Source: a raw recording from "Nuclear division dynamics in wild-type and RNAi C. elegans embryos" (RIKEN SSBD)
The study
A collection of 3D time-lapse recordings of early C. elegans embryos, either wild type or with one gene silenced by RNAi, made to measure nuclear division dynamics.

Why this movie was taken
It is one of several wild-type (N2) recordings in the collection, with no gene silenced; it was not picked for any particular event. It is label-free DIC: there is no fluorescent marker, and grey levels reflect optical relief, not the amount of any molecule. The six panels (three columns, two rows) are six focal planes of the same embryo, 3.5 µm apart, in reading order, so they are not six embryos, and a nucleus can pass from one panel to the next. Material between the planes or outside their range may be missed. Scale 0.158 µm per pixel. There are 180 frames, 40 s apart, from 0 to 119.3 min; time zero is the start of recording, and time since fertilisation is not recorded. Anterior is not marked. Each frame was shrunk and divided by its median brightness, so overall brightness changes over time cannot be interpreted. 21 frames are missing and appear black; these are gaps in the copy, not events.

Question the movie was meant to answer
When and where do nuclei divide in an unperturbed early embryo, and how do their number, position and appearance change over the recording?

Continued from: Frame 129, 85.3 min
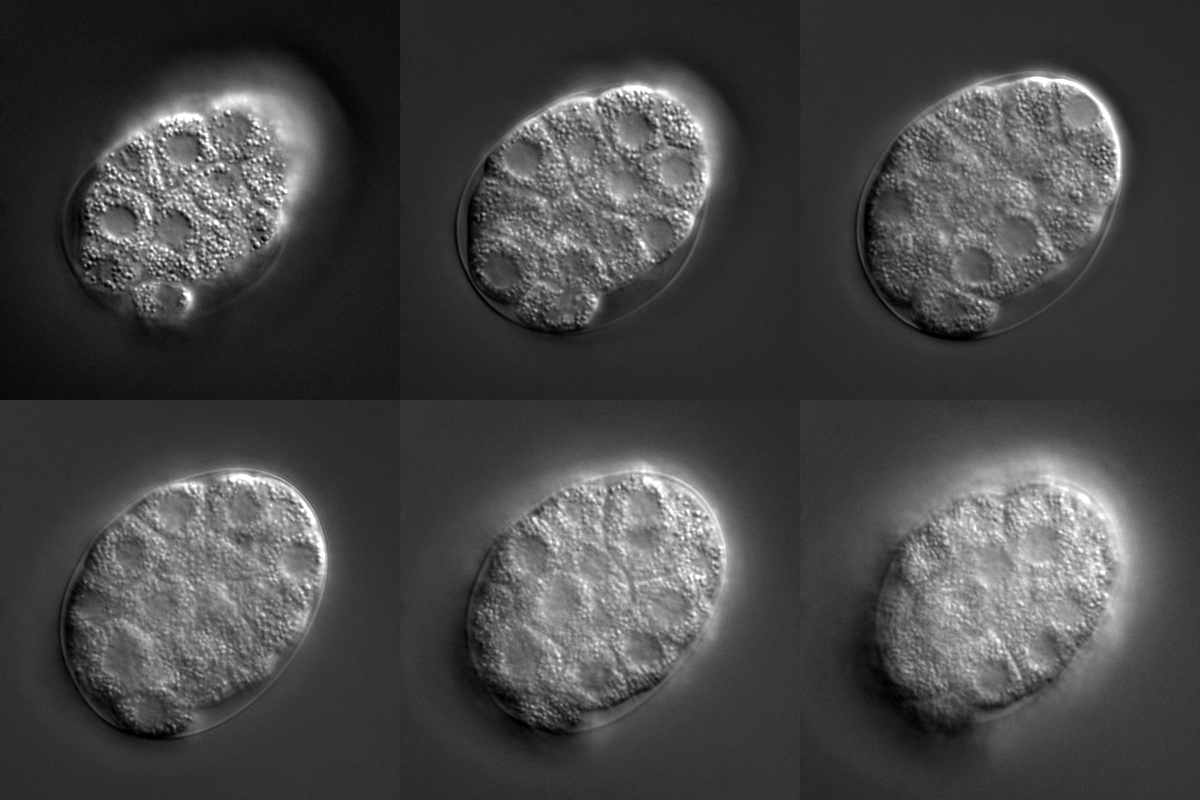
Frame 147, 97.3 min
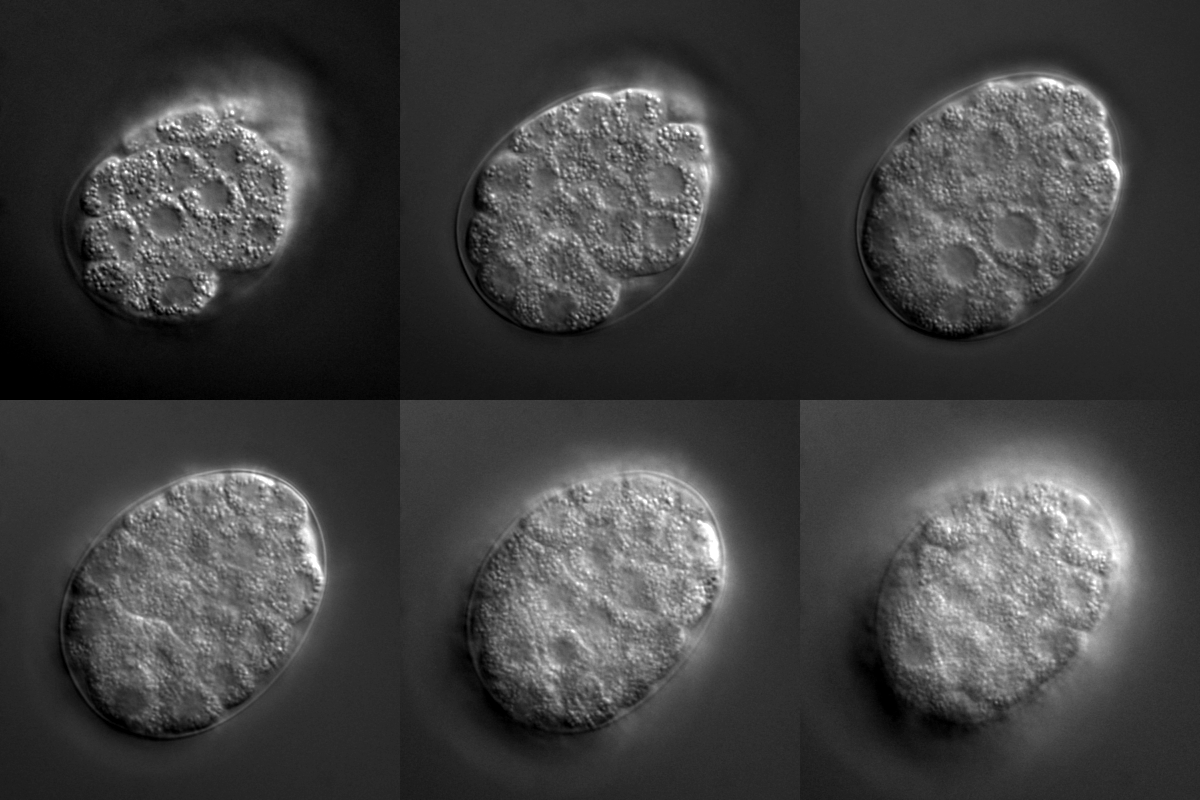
The AB lineage has gone through another largely synchronous division, taking its sixteen cells toward 32, while the E pair remains in its long interphase. AB nuclei stay mostly smooth through 89.3 min. Several blur in the deeper planes by 93.3 min while some in the second plane are still crisp, so mitotic entry is slightly staggered. By 97.3 min the anterior and dorsal margins are scalloped by smaller, rounded cells; unresolved nuclei in deeper planes suggest late mitosis or early re-formation. This entry comes roughly 25–30 min after the last, against about 16 min earlier, showing that the AB cycle is lengthening.

Two large, sharp nuclei, probably Ea and Ep, lie in the third plane beneath smaller cells. Neighbouring cells also round out into the ventral gap, narrowing it without closing it. This strengthens the case for gastrulation, though repacking during divisions could contribute.

The C pair probably divided just ahead of the AB round. Two large nuclei in the fourth and fifth planes, in the places the C daughters took up after their birth, lose their outlines together at about 86–86.6 min, become elongated clear zones by 87.3 min, and are gone by 89.3 min, about 24 min after C's own mitosis. If all these divisions completed, the total is in the mid-forties, but not every cell is resolved.

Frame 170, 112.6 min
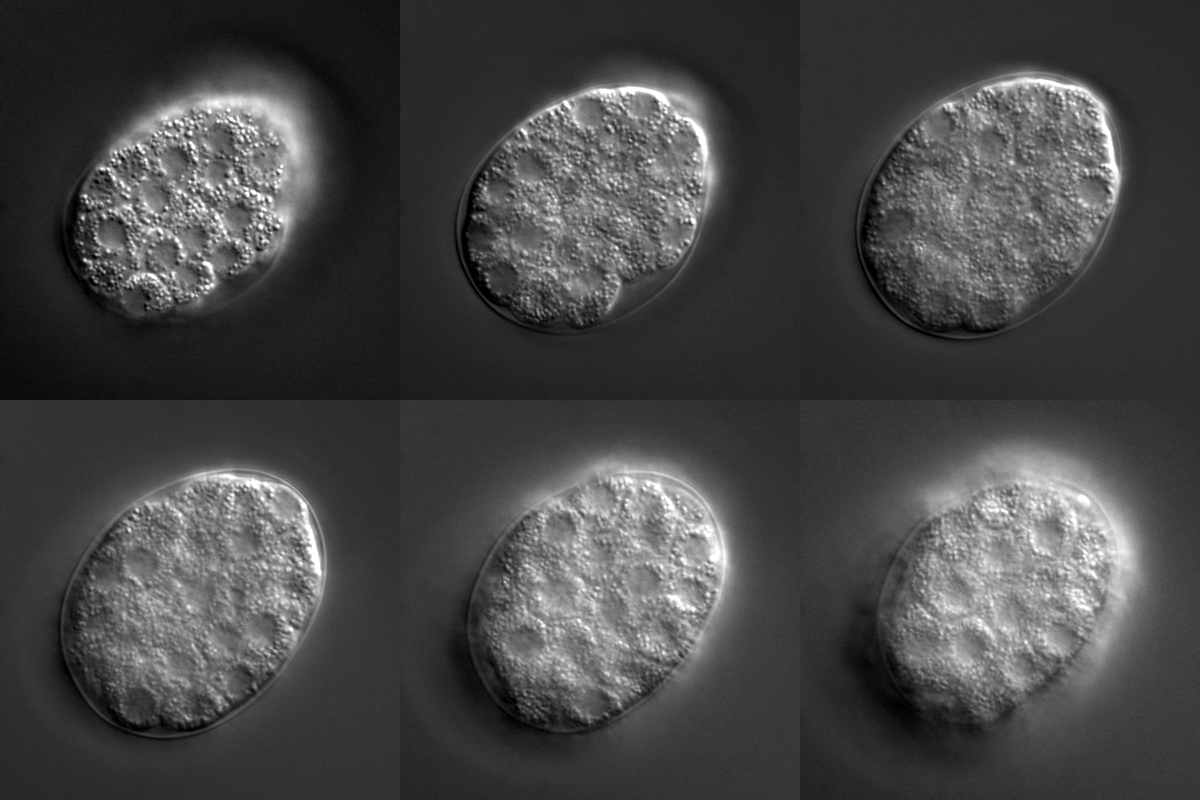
The E pair has ended its long interphase, and at least Ea has divided, while probable MS descendants divide around the ventral gap. Two large, sharp E nuclei remain beneath the surface in the third plane at 102.6 min. The anterior one, presumably Ea, shifts to the fourth plane and becomes an elongated clear zone by 104.6 min; this splits, and by 107.3 min two small nuclear areas lie about 9 µm apart and persist. Ep follows 2–3 min later, losing its crisp edge at 106–107.3 min; its daughters are not resolved. This comes about 45 min after E divided, reflecting the gut lineage's lengthened cycle. In other work the E2 cells divide right–left (PMC4817974). Here Ea's axis lies within the plane, roughly transverse to the long axis, so it fits a right–left division only if the embryo has rolled from its earlier side view.

New boundaries cut the ventral cells in the first plane from about 105 min, then those nearer the posterior end by 110.0 min, and small nuclei re-form by 112.6 min. The smaller cells largely fill the gap there, but a recess persists in the second plane, so E's covering is advanced rather than demonstrably complete.

AB nuclei have re-formed and the scalloped margins have smoothed, confirming that the previous AB round finished. The embryo probably approaches 50 cells.

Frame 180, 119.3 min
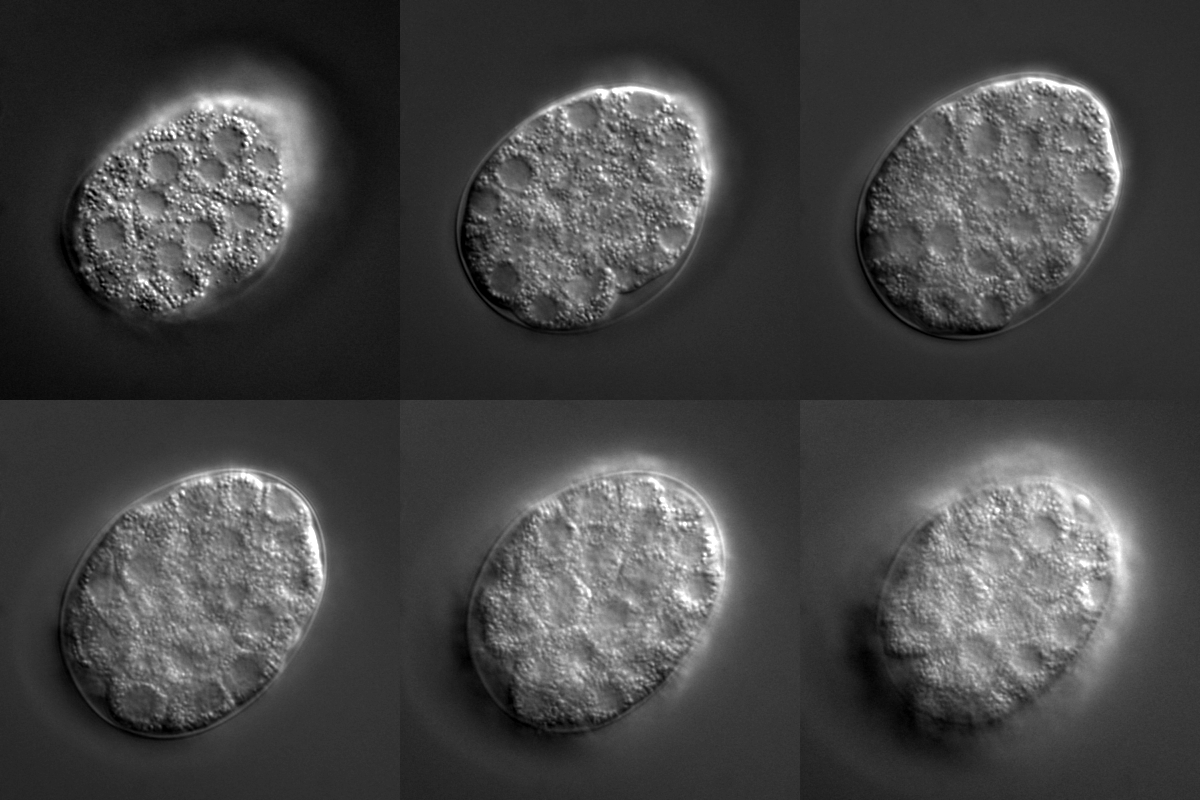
The embryo ends the recording with its lineages still out of phase. On the presumed right side, cells are mainly in interphase: their nuclei in the first two planes stay smooth, and several enlarge after the recent divisions. On the left, large nuclei in the fifth and sixth planes, crisp at 114.6 min, blur between 116 and 119.3 min, most clearly toward the posterior. That suggests a new mitotic entry, perhaps by C descendants or early AB cells, but no furrow is resolved and shifts in depth could contribute.

Two rounded nuclei in the interior move up from the fourth to the third plane between about 112.6 and 114.6 min, sharpen, and stay there to 119.3 min. They can be followed back to the two that separated when Ea divided, so the Ea daughters have rebuilt their envelopes and are in interphase inside the embryo. Ep's daughters still cannot be assigned among the other interior clear areas, so four E cells are likely but not all identified.

The ventral recess becomes shallower but persists in the second plane, so surface sealing remains incomplete. With over 50 cells likely, division and gastrulation are proceeding together.

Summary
This wild-type embryo divides without net growth inside its shell. Polarity and lineage-specific timing turn one zygote into cells that divide out of step. The pronuclei, paired at 0 min, lost their boundary by 1.3 min; the spindle then aligned with the long axis, and an off-centre furrow followed at 4.7–5.3 min. AB then cleaved at about 20–21 min and the smaller P1 at 22.7 min, giving the four-cell rhomboid. The AB pair divided at 31–37 min, largely through the depth and with a tilt. EMS followed at about 39–40 min and P2 around 42–44 min, which gave eight cells. Further AB rounds peaked near 48–51, 68 and 93–97 min, while MS, E (57–60 min), C (62–66 min) and P3 (68–71 min) lagged. Dividing cells rounded and opened clefts, then flattened together, probably by cortical relaxation and adhesion. From about 85 min the E pair lay deeper as neighbours spread into the ventral gap, which suggests gastrulation; Ea then divided inside the embryo at 104–107 min. Probably over 50 cells were present at 119.3 min, with a ventral recess still open. Molecular causes come from other work; DIC shows none directly.

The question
The movie answers this partly. Up to about 24 cells (75 min) it answers well: smooth nuclei vanish at envelope breakdown and return small, then enlarge. The frames at 0–5.3, 15.3–24.7, 30.7–44 and 48–71 min give the order AB, P1; then the AB pair, EMS, P2; then the AB four, MS and E, C; then the AB eight with P3 just behind. Nuclei re-form near new boundaries and move inward, and they look smaller by the end than at four cells. Later it shows rounds rather than every event: MS daughters at 78–85 min, probably the C pair at 86–89 min, AB at 91–97 min, Ea at 104–107 and Ep from 106–108 min. Late counts, the individual AB divisions and Ep's daughters are uncertain, because nuclei overlap between six planes and frames are missing.

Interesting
1. AB cycles lengthen unevenly. Successive mitotic entries are about 15–16, 16, 16–20 and 25–30 min apart. In other work, AB cycle duration rises as cell volume falls, through a longer interphase (PMC4309120); diluted maternal regulators or zygotic transcription could also contribute. I am confident of the trend, less of the cause. Test: track histone-GFP nuclei at finer intervals while altering ploidy, cell volume or transcription.

2. The AB pair's divisions tilt at 34–37 min, leaving the deeper daughters more anterior, and AB itself swung abruptly at 18.7–19.3 min. Both fit the skews that chiral cortical flow drives in AB-lineage divisions in other work (PMC7394549), the later one breaking left–right symmetry. The movements are clear, but the cause is inferred and one embryo cannot show consistent handedness. Test: image cortical myosin and spindles across many embryos, perturbing RhoA signalling or formin.

3. The E nuclei lie deeper by 85 min, about 20 min before their mitosis at 104–108 min, yet the ventral recess persists to 119.3 min. Inward movement and surface sealing may be separate steps. I am moderately sure, since neighbour divisions or a roll could contribute; Ea's in-plane division axis makes a roll plausible. Test: combine E-lineage, membrane and myosin markers, then block apical constriction or delay MS-daughter division.

